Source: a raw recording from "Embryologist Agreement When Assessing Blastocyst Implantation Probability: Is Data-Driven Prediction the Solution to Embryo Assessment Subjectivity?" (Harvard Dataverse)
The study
Embryologists and a computer model graded videos of human IVF embryos for implantation probability, and three embryologists also gave morphology scores. There are no treatment or control groups. The grade and outcome of this embryo are not given.

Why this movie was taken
It is one recording of many, collected for grading and not chosen for any particular event, so it may be uneventful. It shows one living human embryo in a round microwell of a time-lapse incubator (EmbryoScope-type, inferred). Grey is label-free transmitted light at one focal plane, with no marker; the large ring is the well wall. There are 406 frames, about 15 min apart, from 19.2 h to 120.4 h on the instrument's clock (zero inferred to be insemination); frame 100 = 44.0 h, 200 = 68.9 h, 300 = 93.9 h, 400 = 118.9 h. The 619 source frames were resampled to even steps by nearest frame, and a later part with no embryo in view was cut. Pixel size, insemination method and culture conditions are unknown; no stimulus is recorded. Corner labels were blanked, and the compressed video was shrunk without registration. Abrupt whole-field changes of position, focus or brightness are probably instrumental.

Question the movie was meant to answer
How does this embryo's appearance change over the recording, and when?

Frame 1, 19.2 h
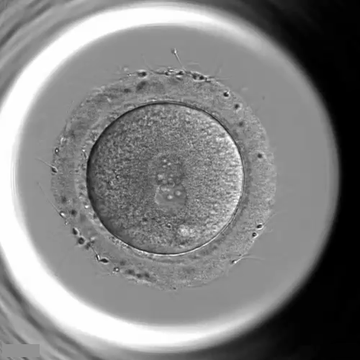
This is a fertilised human egg, a zygote at the two-pronucleus stage, still holding the maternal and paternal genomes in separate nuclei. Two pronuclei lie pressed together near the centre of the granular cytoplasm, each containing several round nucleolar precursor bodies, some of them gathered near the shared border. In human zygotes, sperm-derived centrosomes and microtubules bring the pronuclei together while their DNA replicates; the envelopes then break down and the first mitosis follows, usually within hours of this time. Neither polar body can be identified with confidence in this focal plane.

A thick zona pellucida, the glycoprotein coat, surrounds the cell, separated from it by a narrow perivitelline space. Many sperm, some with visible tails, remain bound on or in the zona, so this egg was probably inseminated conventionally rather than by injection. After normal fertilisation, cortical granule release modifies the zona and helps prevent further sperm entry; two pronuclei fit with a single sperm having entered.

The recording can follow cleavage, which divides the cytoplasm without growth, then, if development continues, embryonic genome activation (known from other work to be major around the 4–8-cell stage), compaction and blastocyst formation. Timing and symmetry are the readouts; without markers, gene activity must be inferred.

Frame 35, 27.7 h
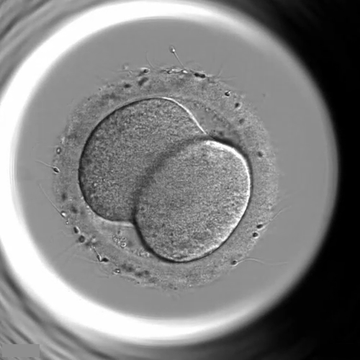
The zygote has completed its first mitosis and is now a two-cell embryo. The pronuclei stay together until 24.9 h, with nucleolar precursor bodies gathering along their shared border; these bodies attach to chromatin, so this probably reflects the parental chromosomes clustering where the pronuclei meet. At 24.9 h fewer bodies are distinct, by 25.2 h the envelopes are barely traceable, and by 25.4 h both pronuclei have vanished from a still-round cell. This fits mitotic kinase (CDK1–cyclin B) activity disassembling the envelopes and letting a spindle capture both genomes, though no spindle is resolved here.

The zygote then stays round for about 2 h, as expected while it assembles the spindle and separates its chromosomes, and cytokinesis itself is brief: the cell is round at 27.2 h, oval at 27.4 h and split in two by 27.7 h, presumably by an actomyosin ring. Breakdown to two cells took about 2.5 h. The blastomeres look roughly equal, one partly overlapping the other, with little fragmentation. No nucleus is clear in either, perhaps because the envelopes are still re-forming or lie out of focus. A small granular cluster beside the cleft could be a polar body or fragments.

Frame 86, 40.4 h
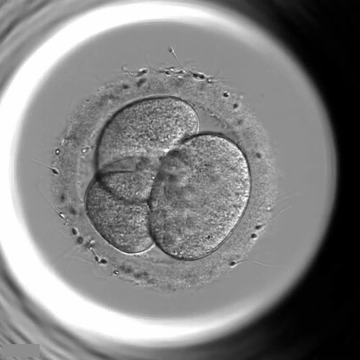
One of the two blastomeres has completed the second round of cleavage, making a three-cell embryo. The blastomere partly behind its sister stays whole through 39.4 h and by 39.7 h is two smaller, overlapping cells, while the sister remains large and undivided. This two-cell phase of about 12 h leaves time for DNA replication, and the split reflects blastomeres running their cycles on separate clocks. Three cells are a normal transient if the sister follows soon.

Both blastomeres deformed soon after the first division. The sister's outer side indents from 28.7 h, most deeply near 29.9 h, and fills out by about 30.9 h; as it does so, from about 30.4 h, the other blastomere is notched on two sides, and it is smooth again by 31.4 h. No extra cell results. Transient blastomere movement lasting a few hours after first cleavage is described in other human embryos (PMC6521525), so this is probably residual cortical actomyosin activity settling down; an abortive cleavage leaving extra nuclei is less likely but cannot be excluded. Streaks begin in the sister beside the contact at about 28 h and spread across it; they may be membrane folds where the blastomeres touch, or disturbed cytoplasm. No nuclei are clearly resolved, so nuclear number remains unknown.

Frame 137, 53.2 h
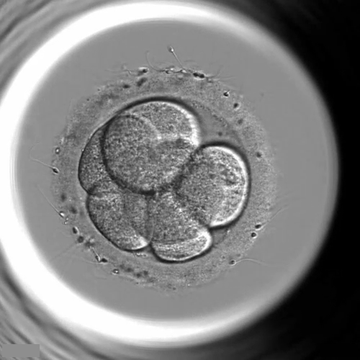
The embryo has finished its second round of cleavage and begun its third. The large undivided sister starts to furrow at 40.7 h and is two blastomeres by 41.2 h, so the three-cell phase lasted only about 1.5 h and the two cell cycles were nearly in step. Division into just two cells makes the earlier worry about an abortive cleavage and extra nuclei less likely, but nuclei remain unresolved.

One of these new daughters then deforms, as cells did after the first division: it elongates at 41.7 h, is pinched so that a knob pushes toward the zona at 42.2–42.4 h, and has rounded up by about 43.7 h without dividing. Post-cytokinetic cortical contraction is again the likely cause.

The four blastomeres then settle against one another for about 8 h, probably replicating DNA. At 52.4 h the blastomere opposite the sister's daughters divides, leaving at least five cells. It apparently descends from the half that cleaved first, giving a cycle of about 12.7 h and suggesting that the early lead carries over. An arc within the large neighbouring cell is probably the new daughter's edge seen through it, though a sixth cell cannot be excluded.

Fragmentation remains slight. Known from other work, major genome activation falls around this stage, but nothing here reports it.

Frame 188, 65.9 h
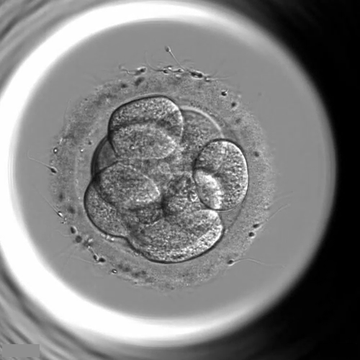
The embryo has completed, or nearly completed, its third round of cleavage and then paused at about eight cells. The large blastomere splits at 53.7 h and the one beside it, on the later-cleaving side, at 54.7 h; the remaining division is hidden by overlap. Counting from the first split at 52.4 h, most of this round took about 2.5 h. Both cells that came from the earlier half apparently divided before the clearly visible later one, so a lead of about 1–2 h between lineages has persisted but is small beside a cycle of 13–14 h. Overlap in one focal plane makes seven or nine cells possible.

From 55.2 to 63.7 h the cells only shift and press together, probably while replicating DNA and relying increasingly on their own transcripts. Small refractile bodies among the central cells may be a few fragments or a polar body.

By 65.9 h the arrangement loosens: the blastomere opposite the topmost one broadens along the zona, and its neighbour draws into a compact oval. This could be mitotic preparation or cortical contraction, but no new division is clear. Outlines remain distinct and rounded, so compaction, the E-cadherin- and actomyosin-driven flattening, is not evident.

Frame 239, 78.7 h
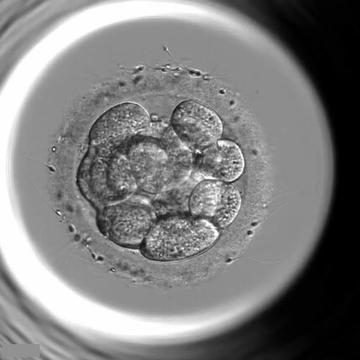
The embryo is in its fourth round of cleavage, moving past the eight-cell stage without settled compaction. Through 70.2 h neighbouring blastomeres press more broadly together on the side away from the compact oval cell, perhaps a first adhesive flattening. By 72.2 h that side is broken into smaller, rounder cells as the topmost blastomere and others apparently divide, fitting mitotic rounding, which loosens contacts in other mammalian embryos. The compact oval cell lags: it is still large at 74.4 h, and by 76.7 h two smaller cells have apparently replaced it.

The broad cell along the zona shows no clear division, so the shape changes at 65.9 h were probably cortical contraction or crowding, not imminent mitosis. Divisions spread over several hours imply drifting cycle clocks. Overlap leaves the count at roughly 10–13.

At 78.7 h deep clefts persist around the outer cells, but borders opposite the late pair are less distinct. That could be early local compaction or simply overlap. Fragmentation remains slight.

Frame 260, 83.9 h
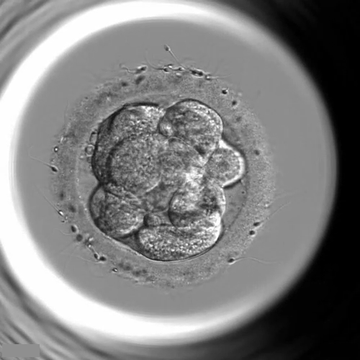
The embryo has begun to compact, drawing its blastomeres into a tighter mass. Change is gradual through 81.2 h as neighbours broaden their contacts. By 82.2 h the deep cleft between the two uppermost outer cells is largely filled, and by 83.2–83.9 h the mass has pulled away from the zona on both flanks, widening the perivitelline space and leaving small fragments beside it. In other human embryos, rising cortical actomyosin tension, with E-cadherin holding the contacts, drives this pulling together; it probably acts here too.

Compaction is incomplete: one of the late pair still bulges outward, while its neighbour has been drawn inward. The broad cell along the zona remains apparently undivided, its inner face pressed in by neighbours. A rounded cell appearing in the upper cleft at 82.2 h could be a new daughter or a deeper cell squeezed outward, so the count stays uncertain. Mitotic rounding could still reverse some of these contacts.

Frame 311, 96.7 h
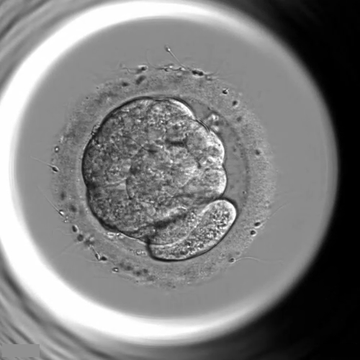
The embryo has compacted into a morula, but at least one cell remains outside it. Compaction advances in bouts, interrupted by cells rounding and dividing. By 86.2 h the central blastomeres have lost most of their separate outlines, while outer cells still bulge. An elongated cell stands out from the flank at 88.2 h and is apparently replaced by two by 88.4 h; several neighbours on that flank then round up, reopening deep clefts until 89.2 h, before flattening again by about 90 h. Outer cells on the opposite flank do something similar at 90.4–91.4 h. By 94.7 h most cells share one smooth contour. Mitotic rounding weakening contacts, and renewed cortical tension and adhesion pulling the daughters back in, would explain this sequence.

The broad cell along the zona stays out, with a deep cleft beside it and coarser granules by 96.7 h. If it is the same cell since 65.9 h, it has shown no clear division for about 30 h, so it is probably arrested or weakly contractile. The line along it could be the overlapping morula edge or a cell boundary. Small fragments are also left outside on the far flank. In other human embryos, excluded cells often carry abnormal chromosome sets (PMC5575028); this movie cannot test that.

At 96.7 h some internal borders and small dark slits reappear. They could be slight relaxation, intercellular gaps or a focus change; no blastocoel is evident.

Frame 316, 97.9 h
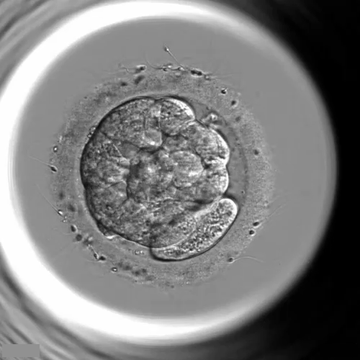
The morula is probably beginning to cavitate, with fluid starting to collect between its cells before any single blastocoel exists. The internal borders seen at 96.7 h sharpen progressively through 97.9 h. By 97.4 h pale wedges separate the rounded central cells from the outer cells on the side facing away from the lobed flank, and a small clear compartment appears above the centre and persists. Sperm on the zona stay similarly sharp, so the focus explanation offered at 96.7 h is now less likely.

In mouse embryos, outer cells seal with tight junctions while Na⁺/K⁺-ATPase drives ion and water movement inward, opening small pockets that later merge; a similar process probably acts here. The mass bulges slightly on its lobed flank, but the lobes also look more distinct, so partial relaxation of compaction or cell rounding before division remains possible. Some clear areas could also be vacuoles inside cells.

The excluded cell remains coarse, undivided and outside, apparently taking no part.

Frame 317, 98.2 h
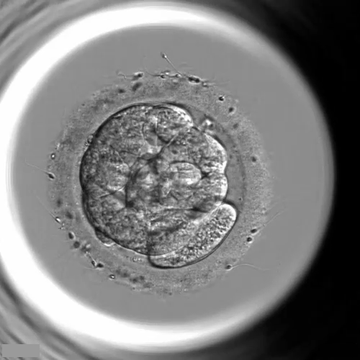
The morula is still rearranging its internal contacts, and fluid has not yet gathered into a single cavity. Within about 15 minutes, the gaps around the central cells become more continuous and several borders between outer and central cells look straighter and more angular, while the outer lobes and their clefts change little. Fluid parting the cells would do this, and so would cells flattening against one another under cortical tension; one interval cannot separate them. The pale rounded profile among the central cells becomes flatter, while the clear compartment above them becomes more wedge-shaped. They may be small fluid spaces deformed by neighbouring cells. The whole well shifts between these frames, but the zona stays equally sharp, so the rearrangement is probably real and not a change of optical section. It is also no larger than in the intervals just before, so this is steady remodelling, not a sudden event.

The morula's overall size barely changes, so there is no sign of net swelling. That makes cavitation, suggested at 97.9 h, still provisional. The excluded cell stays granular, undivided and outside the mass.

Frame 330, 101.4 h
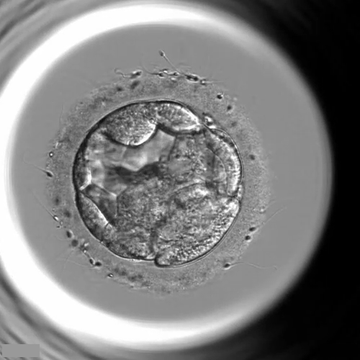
The embryo has cavitated and is now an early blastocyst, which settles the doubt left at 98.2 h. Through 99.2 h, clear wedges multiply between cells near the earlier compartment and on the flank away from the lobes. By 99.7 h they lie beneath rounded outer cells, and by 100.4 h they form one angular blastocoel that keeps enlarging. The order fits small pockets joining, probably driven by ion pumping and water entry behind a sealed outer layer.

Net swelling is now evident: the embryo widens by roughly 15%, its lobes smooth out and it nearly fills the perivitelline space, while the zona shows no clear thinning. Outer cells beside the cavity flatten as presumptive trophectoderm, although two still bulge inward. The remaining cells crowd opposite the cavity, but an inner cell mass cannot yet be distinguished.

The excluded cell is squeezed against the zona and its border with the embryo becomes indistinct. Its coarse granules and end notch persist, so it is probably compressed or overlapped, not clearly incorporated.

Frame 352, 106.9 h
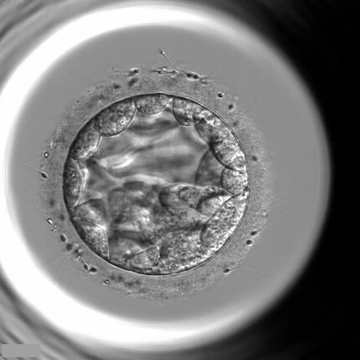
The early blastocyst is expanding, but not without interruption. Its outer layer leaked or contracted at 103.4 h: within about 15 minutes the section shrank by roughly an eighth, the cavity narrowed and the smooth outline broke back into lobes. It regained its former size by about 105 h, so any breach of the seal was brief. Fluid entry then outpaces leakage, growth is fastest from 105.2 h, and by 106.9 h the embryo is about 12% wider than at 101.4 h and its cavity fills more than half of this section. It presses against the zona, whose embedded sperm are carried outward as the coat stretches and thins slightly.

The presumptive trophectoderm becomes a ring of more, smaller cells. One bulging outer cell rounds up by 101.9 h and later appears as several, so it has probably divided; neighbours may also have been drawn into view. These cells still bulge inward, so the epithelium is not yet thin. Streaks across the cavity are probably stretched trophectoderm out of focus.

Opposite the cavity, cells look separate and rounded from 103.4 to 105.2 h, then flatten together, but no compact inner cell mass is clear. The excluded cell's end notch had smoothed away by 103.2 h, returned when the embryo shrank and vanished again as it refilled. That reversibility favours compression against the zona over incorporation.

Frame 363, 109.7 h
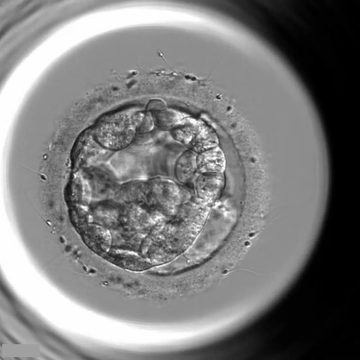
The blastocyst has partly collapsed: its outer epithelium has probably lost its seal, letting blastocoel fluid escape faster than ion pumping can replace it. From about 107.2 h to 109.4 h it fills the zona with almost no further widening, as the coat resists expansion. By 109.7 h, within about 15 minutes, its section has shrunk by roughly a quarter, already more than in the contraction at 103.4 h, and the cavity has shrunk most. The embryo peels away on one flank while the zona recoils only slightly. Its presumptive trophectoderm cells become thicker and rounder, as expected when stretch is released; actomyosin contraction probably helps. In mouse blastocysts, pressure can break junctions around dividing cells, but no leak site is identifiable here.

Before the collapse, the cells opposite the cavity gained a smoother, flatter face from 107.4 h, suggesting a more cohesive presumptive inner cell mass. They now look lumpier but remain together.

A pale body with a granular end lies in the reopened gap. It could be the excluded cell, a degenerating cell or extruded material; a clear bleb also protrudes from another side. Residual fluid leaves re-expansion possible.

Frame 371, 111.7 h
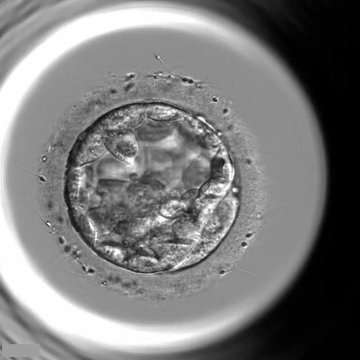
The blastocyst has bottomed out its collapse and is refilling, so its outer epithelium has probably resealed and ion pumping is again drawing in water faster than it leaks. At 109.9 h its section is about 40% smaller than before the collapse, the cavity is nearly closed in this plane and its walls are thick and rounded. Fluid spaces reopen by 110.4 h, and by 111.7 h the embryo again nearly fills the zona. The zona has recoiled, so the section is still about a sixth smaller than at 109.4 h: contact with the coat returns in under 2 h, but lost size does not. So quick a start to refilling suggests a temporary leak rather than lasting epithelial damage. The clear bleb is gone by 111.4 h, and presumptive trophectoderm cells flatten again as they are stretched.

At 110.7–110.9 h one cell spans the cavity, adhering to both the outer wall and the cells opposite. By 111.4 h the far contact has apparently given way, leaving it hanging inward with a tapered end. The opposite cells remain loosely outlined, with no compact inner cell mass.

The pale granular body stayed outside throughout and is now pressed against the zona. If it is the excluded cell, it was compressed, not incorporated.

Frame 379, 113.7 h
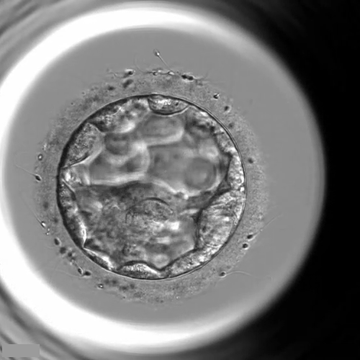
The blastocyst has recovered and is expanding again: blastocoel fluid accumulates steadily, and the embryo widens by about 8%, with no sign of another leak. The zona is stretching and thinning, since its inner face moves outward further than the sperm embedded near its outer surface. Presumptive trophectoderm cells spread into scalloped crescents tapering toward their junctions, as expected under tension, though several still bulge inward. Blurred polygonal outlines across the cavity support the earlier reading of out-of-focus trophectoderm; one round profile may be a nucleus.

The hanging cell loses its tapered end by 111.9 h and draws back toward the wall, then blurs, so it has probably relaxed into the epithelium or moved out of focus. Opposite, cells gain a smooth shared border from 112.4 h, making a cohesive presumptive inner cell mass more plausible, although its depth is unclear.

The line separating the pale granular body from the embryo disappears by about 112.4 h, and a thick granular region there now faces the cavity directly. My earlier conclusion against incorporation was therefore too firm: the body may be incorporated, or flattened and overlapped.

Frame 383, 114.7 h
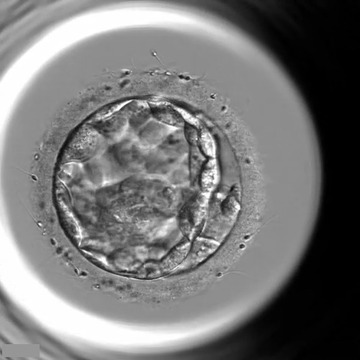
The blastocyst has sprung another leak, its third contraction after those at 103.4 and 109.7 h, so blastocoel fluid is again escaping faster than pumping replaces it. Until 114.4 h it was still expanding, widening by about 5%; within 15 minutes its section shrinks by roughly a fifth and the zona recoils slightly, fitting release of built-up pressure. Only one flank peels away, where the presumptive trophectoderm shortens into a beaded chain of thicker cells; the opposite flank stays against the zona. The cavity remains open, unlike at 109.9 h, though this collapse may not have finished. No leak site is visible, and peeling need not mark it.

The retreating wall leaves a pale body with a dark granular end outside, near the earlier one's position. Incorporation, which I reopened at 113.7 h, is therefore less likely: probably the same body was flattened and overlapped.

The presumptive inner cell mass stays cohesive. From 113.9 to 114.4 h an oval cell is outlined within or over it, but depth is uncertain.

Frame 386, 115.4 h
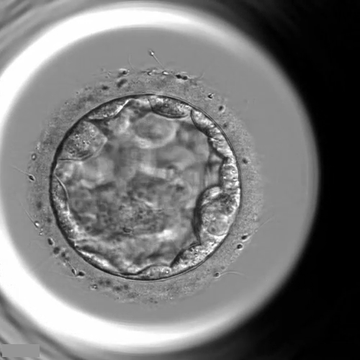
The blastocyst is already refilling after its latest leak, so the seal probably failed only briefly and fluid uptake quickly regained the lead. The retracted flank is almost back against the zona by 114.9 h and follows it along nearly its whole length by 115.4 h, while the zona widens slightly again. Contact returns in under an hour, against nearly two after the deeper collapse at 109.7 h: less fluid was lost, and the cavity never closed. Size is not yet restored, because the zona recoiled with the embryo and the section is still roughly a tenth smaller than at 114.4 h. The beaded presumptive trophectoderm cells on that flank lengthen along the zona, as renewed stretch would require.

The returning wall traps the pale granular body, which is compressed into a rounded mass. A thin layer of trophectoderm arches over it, bulging into the blastocoel and separating the two, so the body has probably stayed outside all along.

The presumptive inner cell mass is outlined clearly at 114.9 h, including an oval cell, but its edge blurs by 115.4 h. That is more likely a shift in depth during refilling than loss of cohesion.

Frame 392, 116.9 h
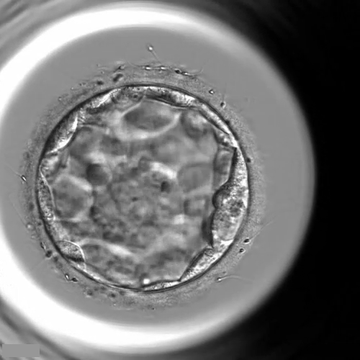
The blastocyst is expanding steadily, with no further leak: ion pumping and water entry into the blastocoel stay ahead of any loss, and the embryo widens by roughly a tenth in 1.5 h. It regains the size it had before the last collapse by about 116 h and then exceeds it. The zona is stretching and thinning, because its inner face moves outward further than the sperm embedded near its outer surface.

The presumptive trophectoderm bears the tension. One large granular cell that bulged into the cavity spreads from 115.7 h and is a thin crescent by 116.4 h, and its neighbours lengthen into tapering wedges. A few cells still bulge inward, so thinning is uneven.

The pale granular body is squeezed into a lens against the zona. The trophectoderm arch over it is no longer separable, but this fits compression better than incorporation.

By 116.9 h, polygonal cells and a central granular patch are clearer across the cavity. The patch may be the inner cell mass seen face-on, or overlying trophectoderm. A dark round profile visible from 116.7 h could be a rounded cell, nucleus or vesicle; a focus shift may have exposed it.

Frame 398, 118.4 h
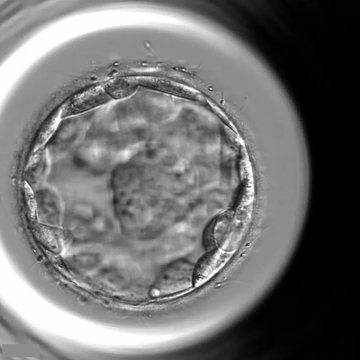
The blastocyst is still expanding without another leak, widening by about a tenth in 1.5 h as fluid entry keeps ahead of loss. The zona yields to this pressure: its inner face moves outward while many sperm near its outer side shift little, leaving a visibly thinner coat. The presumptive trophectoderm on the upper flank now has a nearly straight, taut inner border, although several cells elsewhere remain thick.

The central granular patch is now more convincingly an inner cell mass seen face-on. One edge sharpens from 117.2 h, and by 118.2–118.4 h it forms a firm border against clear blastocoel, with few internal cell outlines, as expected of cohesive cells. A focus shift probably contributes, so this need not be new compaction. The dark round profile beside it fades by 117.7 h, leaving its identity open.

On the flank with the thick granular region, a smooth round body becomes outlined from 117.7 h, with a dark crescent bulging into the cavity beside it. It could be a trophectoderm cell rounding for mitosis, or the trapped body under its arch; no division is visible.

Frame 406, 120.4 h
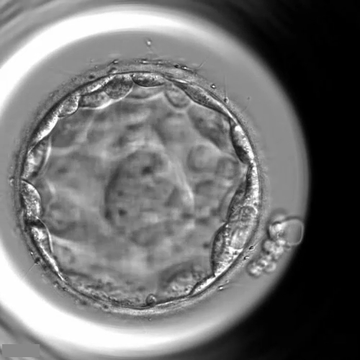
The blastocyst may have begun to push material through its stretched zona. A speck appears just outside the coat at 119.2 h, beside the flank holding the trapped pale body. It becomes a granular cluster by 119.4 h, extends along the coat to nearly its full length by 119.7 h and carries a large clear bleb by 120.2 h. Stepwise growth from one place suggests blastocoel pressure forcing trophectoderm blebs, or debris from the trapped body, through a small opening; the trapped body flattens over the same period. No opening or connection is visible in this plane, and the cluster sharpens as it grows, so debris drifting or rising into focus remains possible. Hatching is not established.

Expansion continues, but slows to about 4% in 2 h, without collapse. The taut upper trophectoderm gives way to more, smaller scalloped cells, perhaps through division, although a depth change could contribute. The round body under the thick flank flattens without visibly dividing, which weakens the mitosis reading.

By 120.2 h the presumptive inner cell mass has a smooth oval outline, strengthening its identification as a cohesive mass seen face-on; because the change is abrupt, focus may explain some of it.

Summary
A fertilised egg divides without growing, then its cells adhere, seal and pump fluid to build a blastocyst. Here the pronuclei faded at about 25.2 h and two cells were present by 27.7 h. Three cells at 39.7 h became four by 41.2 h; a third round at 52.4–54.7 h gave about eight, and further asynchronous divisions began near 72 h. Cells deformed transiently after each of the first two rounds. Compaction, probably driven by cortical actomyosin tension and cadherin adhesion, began near 82 h and, interrupted by bouts of cell rounding at 88–91 h, produced a morula by 94.7 h, leaving one cell outside. Small fluid spaces apparently joined into a blastocoel by 100.4 h. Expansion stretched the presumptive trophectoderm and the zona, interrupted by three contractions at 103.4, 109.7 and 114.7 h, probably temporary leaks; all were followed by refilling. A cohesive central mass, probably the inner cell mass seen face-on, became convincing from 118.2 h. By 120.4 h the blastocyst was widely expanded inside a thin zona, with a blebbed cluster outside. Hatching was not established.

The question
The movie answers this clearly for the main stages and partly for the details. The embryo changes from a two-pronucleus zygote (19.2 h) to loosely packed blastomeres (78.7 h), an early blastocyst (101.4 h), a blastocyst restored to its size before the deepest collapse (113.7 h) and an expanded blastocyst with a thin zona (120.4 h). Appearance changes fastest at divisions, at cavitation (99.2–101.4 h) and at the three contractions, each of which begins within about 15 minutes. Cell counts beyond four, nuclear number, inner cell mass quality and hatching remain uncertain, because cells overlap in one focal plane and focus may shift. Nothing here shows the grade, chromosome content or implantation potential.

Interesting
1. One cell stayed outside the morula, showing no clear division from 65.9 h and keeping roughly its eight-cell-stage size; a pale body later trapped against the zona is probably the same cell. It could be an arrested cell with an abnormal chromosome set, as found in excluded cells of other human embryos (PMC5575028). I am fairly confident of exclusion, but not of its cause. Multi-plane imaging with a nuclear marker, then sequencing the body and the embryo separately, would test this.

2. Recovery time followed depth only loosely. The deepest contraction (109.7 h, about 40% of the section by 109.9 h) took nearly 2 h to regain contact with the zona and about 4 h to regain its size; those at 103.4 h (about an eighth) and 114.7 h (about a fifth) each took about 1.5 h to regain size. All may be pressure-driven junction leaks; the contractions are clear, the mechanism is not. Repeated collapse is linked to lower euploid and live-birth rates in pooled studies (PMC10546075), which one embryo cannot test. Fluorescent dextran, junction imaging and pressure measurement in donated embryos could locate leaks.

3. Between 113.7 and 120.4 h the zona appears to thin more than stretching alone predicts, judging by rough shell volume, while a cluster appears outside. Local zona digestion or a breach is possible, with low confidence; water squeezed from the coat, or a change in how much of it is in focus, could also explain the thinning. Another embryo in the deposit also carries growing blebs outside its stretched zona. Focal stacks, protease inhibition and a membrane label would distinguish stretching, digestion and drifting debris.

